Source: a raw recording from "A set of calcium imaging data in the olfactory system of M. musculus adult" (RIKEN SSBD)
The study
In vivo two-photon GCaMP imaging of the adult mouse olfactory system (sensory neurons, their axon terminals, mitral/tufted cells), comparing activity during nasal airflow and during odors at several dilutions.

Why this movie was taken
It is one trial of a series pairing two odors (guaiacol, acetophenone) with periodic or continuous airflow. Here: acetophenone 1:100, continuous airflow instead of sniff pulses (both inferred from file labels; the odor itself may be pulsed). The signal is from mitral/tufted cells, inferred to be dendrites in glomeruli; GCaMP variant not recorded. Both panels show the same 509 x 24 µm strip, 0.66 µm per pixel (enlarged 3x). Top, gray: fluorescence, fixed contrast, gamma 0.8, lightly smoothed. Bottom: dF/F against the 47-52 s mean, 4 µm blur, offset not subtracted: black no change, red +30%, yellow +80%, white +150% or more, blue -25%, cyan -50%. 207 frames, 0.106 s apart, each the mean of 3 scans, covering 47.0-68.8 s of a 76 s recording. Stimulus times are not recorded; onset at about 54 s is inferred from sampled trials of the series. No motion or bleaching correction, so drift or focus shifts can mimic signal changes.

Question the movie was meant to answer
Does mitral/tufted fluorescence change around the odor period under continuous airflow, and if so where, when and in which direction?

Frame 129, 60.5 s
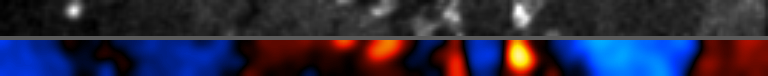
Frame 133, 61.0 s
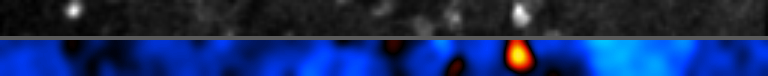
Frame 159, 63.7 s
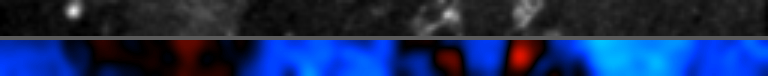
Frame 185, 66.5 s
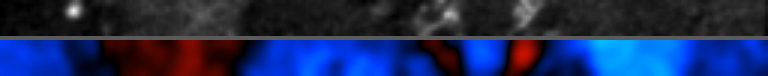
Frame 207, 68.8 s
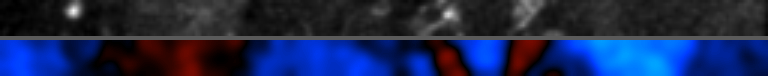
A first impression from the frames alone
Post-odor silencing looks like a fluorescence floor, and resting texture disappears with the flicker. Seen: domains that had responded sit at about -15 to -40%. Spontaneous flicker nearly vanishes, most clearly in the textured domain, whose bright fine texture at rest also fades to the dimness of its neighbours. The stretch that never responded keeps flickering. Inference: much of the resting GCaMP signal may reflect tonic activity that is switched off, so the depth of dF/F could measure how active a domain was before odor rather than how strongly it is inhibited. The textured domain is brightest at rest and goes deepest, as this predicts.

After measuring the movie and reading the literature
After odor, some smell-map units go quiet
After an odor ends, several patches of olfactory-bulb output-neuron dendrites become dimmer than before it and stop flickering, which fits their ongoing background activity being switched off, but which patches dim depends on the odor and not simply on how bright they were at rest.

Mitral and tufted cells fire without odor, so their dendrites carry a resting calcium signal that can fall as well as rise. The reader proposed that after acetophenone this signal is switched off, and that depth of dimming reports how active a domain was before. Two limits come first: no input block, spike record or calcium-independent channel exists here, so the source of resting light stays inferred; and the across-odor test of the depth claim came out against it.

The dimming is real. With gamma undone, the textured domain drops from 50.8 to 18.8 and the outermost from 15.2 to 4.5, while the stretch beside the body returns to rest. Offset makes displayed dF/F understate this; the textured domain loses about 56%. The body barely moves and the pattern is retained.

Flicker falls with it. Under continuous airflow, 14 of 28 domain-trials dim by more than 20%, all 14 with shared flicker below half of rest; none of the other 14 falls below 0.6. These are 14 domain-odor pairs, each repeated once, in one strip. One periodic-airflow domain loses modulation without dimming. Two details were misread: texture dims in proportion instead of vanishing, and the 'unresponsive' stretch is suppressed during the odor in six of six trials.

Loss of ongoing activity is the best explanation. With periodic airflow, sniff-locked modulation also collapses after the odor. But these are not hard floors, since textured and far domains start to rise, and indicator insensitivity may exaggerate the lost flicker.

Depth as a measure of prior activity fails as stated. The textured domain is brighter before guaiacol than before acetophenone, yet guaiacol leaves it only 14-16% dimmer. In acetophenone trials the brightness-depth relation depends on assumed black level; in guaiacol trials it is strong, though only one domain dims much. Relative flicker predicts depth with acetophenone (six domains) but not guaiacol. Inference: tonic activity limits what can be lost; the odor determines whether it is lost. The circuit cause is untested.

Nothing here is conceptually new. The nearest opened paper shows glomerulus-specific basal activity, abolished by TTX; baseline-limited suppression and paired spike-calcium inhibition are also published. What remains is a new instance: paired post-odor loss of brightness and flicker, in odor-dependent sets of domains. The source paper could not be opened.

One lead: in one trial the textured domain regains sniff modulation while still dim, with shifted timing. Leakage is unlikely, but other domains shift too, so residual odor is the simpler reading.

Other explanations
1. GCaMP insensitivity or background floor at low calcium: about 30% as contributor to lost flicker. For: flicker falls faster than brightness; several minima are near 16-20. Against as sole cause: brightness itself falls, and in 99 the left textured strip regains amplitude 5.5-6.3 at F about 27, under half its resting 59. 
2. Shot noise or multiplicative scaling: 10%. Against: shared covariance, and the drop exceeds proportionality in 97/98. 
3. Motion, focus, bleaching, laser drift: under 5%. 
4. Hemodynamic or pH dimming after activity: about 10%. For: follows activation. Against: textured is strongly driven by guaiacol (about 100 vs 63) yet dims little; odor-evoked mean does not predict depth in 97/98 (rho -0.18, -0.25). Not excluded without a calcium-independent channel. 
5. Selective loss of texture: not supported. 
6. Depth set by resting brightness alone: not supported across odors.
7. Rendering: three-scan averaging, smoothing, gamma and 8-bit clipping cannot create domain-specific, odor-specific dimming. Averaging does hide fast flicker, and the uncorrected offset did distort dF/F depth and its ordering. The excerpt ends at 68.8 s, so full recovery is unseen.

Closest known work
NEAREST: PMC13116878 (opened; Fink et al. 2026): ratiometric imaging in awake mice shows stable glomerulus-specific basal activity; TTX wipes out map differences, active glomeruli show ongoing calcium fluctuations, nostril plugging lowers the level, and the authors say basal activity enables graded decreases to odor. Same: resting signal reflects firing, with flicker, and can be removed. Differs: no post-odor silencing test, awake, other indicator, not M/T-specific. Left as new here: paired fall of brightness and flicker after an odor, in different domains for different odors, in one strip. 
PMC6597857 (opened): detectability of inhalation-linked M/T suppression with GCaMP6f 'was clearly dependent on baseline activity levels in individual cells'. Same: baseline limits visible suppression. Differs: single cells, during inhalation. 
PMC3578271 (opened): simultaneous recording and calcium imaging of an INHIBITED juxtaglomerular neuron; during odor. 
PMC7815594 (opened): tonic firing gives a high calcium baseline and its inhibition gives negative deviations; zebrafish data and simulation. 
PMC8059884 (opened): suppressive M/T calcium signals nearly always accompany reduced glutamate input; mechanism candidate. 
PMC5719977, PMC3610170 (opened): no matching post-odor claim in passages read. PMC8275716 (opened): inhibitory odor-evoked M/T photometry signals. PMC4585128, PMC11908152: openings only.

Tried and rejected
Raw ROI temporal SD: rejected as flicker measure because shot noise contributes; replaced by split-half covariance with a pre-odor split-half null. Brightness-depth correlation in 97/98: rejected as evidence because it moves from about -0.1 to -0.75 with the assumed black level. Fixed common floor in absolute units: not established; minima differ among domains (about 4 to 18 in 97), and far and beside-body minima are also close to a fixed fraction of their own baselines. Texture vanishing, focus, motion: rejected. Odor-period mean response as predictor of depth: weak. Far-domain leakage as cause of the late modulation in 99: tested, unlikely.

